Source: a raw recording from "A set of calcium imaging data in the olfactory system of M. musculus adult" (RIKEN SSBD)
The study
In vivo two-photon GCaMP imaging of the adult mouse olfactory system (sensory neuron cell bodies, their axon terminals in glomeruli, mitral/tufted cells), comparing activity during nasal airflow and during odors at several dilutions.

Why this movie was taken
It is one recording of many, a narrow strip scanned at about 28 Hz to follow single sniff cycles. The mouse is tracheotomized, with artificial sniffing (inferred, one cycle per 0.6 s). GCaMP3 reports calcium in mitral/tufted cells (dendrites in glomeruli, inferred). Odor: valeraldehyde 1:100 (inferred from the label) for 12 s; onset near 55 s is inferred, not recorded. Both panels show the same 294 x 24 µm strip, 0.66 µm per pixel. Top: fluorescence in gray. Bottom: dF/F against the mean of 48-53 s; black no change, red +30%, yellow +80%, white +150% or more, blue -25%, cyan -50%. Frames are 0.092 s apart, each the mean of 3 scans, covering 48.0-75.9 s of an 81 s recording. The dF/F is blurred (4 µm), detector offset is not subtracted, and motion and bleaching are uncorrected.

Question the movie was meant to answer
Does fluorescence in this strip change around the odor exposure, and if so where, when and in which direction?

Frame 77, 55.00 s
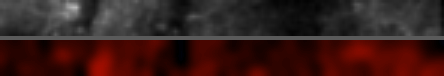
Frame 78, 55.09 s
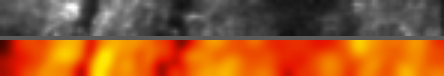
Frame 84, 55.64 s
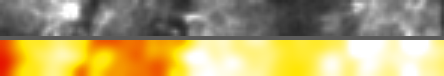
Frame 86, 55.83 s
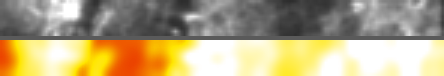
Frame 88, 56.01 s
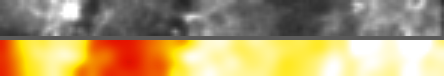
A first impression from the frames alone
An airflow-insensitive territory answers the odor among the first, then drops out within about 3 s while its neighbours stay active. Seen: this neuropil showed no clear 0.6 s rhythm before odor. It led the small rise at 55.00 s and was among the brightest at 55.09 s, then peaked by 55.18 s near 70% and was within 10% of baseline by 58.04 s. Territories on both sides stayed tens of percent above baseline and followed each sniff. The notes report the same transient in all four trials. Established: periglomerular GABA, presynaptic inhibition of sensory axons and receptor adaptation can each shorten a response. Inference: the pairing of weak airflow coupling, early odor onset and rapid loss may mark one glomerulus whose strong early input recruits unusually strong local inhibition, or whose receptor adapts fast. The simultaneous activity next door argues against bleaching or a whole-field focal change.

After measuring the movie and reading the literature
A patch answers odor briefly, then falls silent
In one strip of a mouse's smell centre, a small patch responds to a strong odor about as early as its neighbours but falls back to its resting level within about three seconds in all four repeats, and its apparent deafness to plain air holds in only two of the four.

One small territory between two dark gaps gives a brief answer to a 12 s odor. In all four trials it rises with the rest of the strip and is back near or below baseline within about three seconds. Its half-decay is 0.74-0.83 s in the gray panel, shorter than left, middle and right in every trial. In the main movie it reaches +79% and is down to +9% by 58-58.6 s. The left and middle neighbours stay 17-44% above baseline at 62-66 s in all four trials; the right neighbour does so in two and itself returns to baseline in the other two.

Image shifts are at most a quarter of a displayed native pixel, and the core does not clip. The 4 µm blur mixes the edges of territories, and averaging three scans limits timing to 92 ms, but neither can produce a decay faster than that of both neighbours. The excerpt ends at 75.9 s, so recovery is seen only in part.

Two parts of the first account are narrowed. The core is among the first, but its lead over left and middle is 4-34 ms at 0.2-0.3 dF/F, below one frame. And it is not airflow-insensitive: a clear sniff rhythm before odor is missing in trials 1 and 2 but present in trials 4 and 5 (0.047 and 0.065, 12-14 times the floor). In those two trials the rhythm drops to about half and one third during odor, then returns over seconds. In trials 1 and 2 it rises slightly with odor instead, and trial 1 shows no later recovery of mean level.

The cause is untested. By inference, sensory input that adapts or overloads at high concentration fits best, with residual odor perhaps driving the later rhythm. The nearest paper opened, PMC8059884, reports glomeruli that become highly adapting as concentration rises, with mitral/tufted calcium following glutamate input. PMC4585128 places habituation in sensory neurons; PMC8474650 shows that the bulb itself can adapt. Local inhibition remains open. The growth of airflow rhythm is shared by left and right, which argues for residual odor or a change of state rather than something special to this glomerulus.

What is seen is one reproducible example of known glomerulus-specific adaptation, in one field of one animal. The likely source paper was not readable. A dilution series, blank trials and sensory-terminal imaging of this field would decide the cause.

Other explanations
1. Strong intraglomerular inhibition (periglomerular or presynaptic GABA), the first reader's lead idea. Untested here. For: sub-baseline level in 2 of 4 trials, active left and middle. Against, from the literature only: PMC8059884 reports glutamate and calcium adaptation indices correlated at r = 0.87 and 0.90, and says presynaptic inhibition contributes little to terminal calcium dynamics. PMC8474650 shows bulb-side adaptation with repeated pulses, which supports this rival. Likelihood 0.3.
2. Lateral inhibition from active neighbours. Not separable from rival 1 with these data. Likelihood 0.12.
3. Bleaching, focus or motion. Shifts at most 0.25 pixel, texture correlation 0.86-0.97, neighbours bright, recovery in 3 of 4 trials. Below 0.03.
4. Light from neighbouring or out-of-focus tissue. Could supply part of the small in-odor rhythm and of the flank's intermediate decay; cannot create a decay faster than both neighbours. Minor.
5. For the growing airflow rhythm: residual odor, or drift of anesthesia or state. Left and right grow too (left 0.046 to 0.082, right 0.054 to 0.126; middle 0.038 to 0.048). Neither excluded.

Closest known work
PMC8059884 (opened): nearest known paper opened. Same: with one odor, some mouse glomeruli respond only just after onset and others throughout; at higher concentration many turn from sniff-by-sniff to highly adapting, and mitral/tufted calcium follows glutamate input. Differs: 2-8 s odors, no late return of rhythm described in passages read. What is left as new: one example with 12 s valeraldehyde, and airflow rhythm that changes between trials.
PMC4585128 (opened): 30 s odor reduces later GCaMP2 glomerular responses; attributed to the periphery. Differs: tests later pulses.
PMC8474650 (opened): output declines more than input over repeated pulses, varying among glomeruli.
PMC4672005 (opened): adapted mitral/tufted spiking resembles lower concentration; no glomerular map.
PMC7378796, PMC13116878 (opened): sniff locking and airflow responses vary.
PMC5517565 (opened): no match to the words searched.
PMC6666444, Lecoq 2009 (not in the open collection; not read): known only through PMC4585128 as fast peripheral adaptation at high concentration; probably the nearest precedent.

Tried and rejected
- Core lead of 75-110 ms: rejected as true latency; fixed thresholds give a sub-frame lead. Each frame averages 3 scans, so unblurred per-scan onset, which the claim needs, cannot be tested.
- 0.1 dF/F threshold in trials 4-5: contaminated by sniff rhythm.
- Colour clipping as the source of the contrast: up to 21% of right-territory and 10% of middle pixels clip at peak in trial 1, which overstates their plateau/peak; the gray panel gives the same order. The gray panel clips about 9-11% of left pixels, where dF/F clips at most 1%.
- Arbitrary window: same test on 23 windows per trial. Windows touching the core are shortest, but in trial 5 the gap to the right end is small (0.83 against 1.1 s).
- Motion or focus: not supported.
- Earlier draft wording that the core rhythm is 'abolished' by odor and rebounds above all others: narrowed to 2 and 1 of 4 trials.

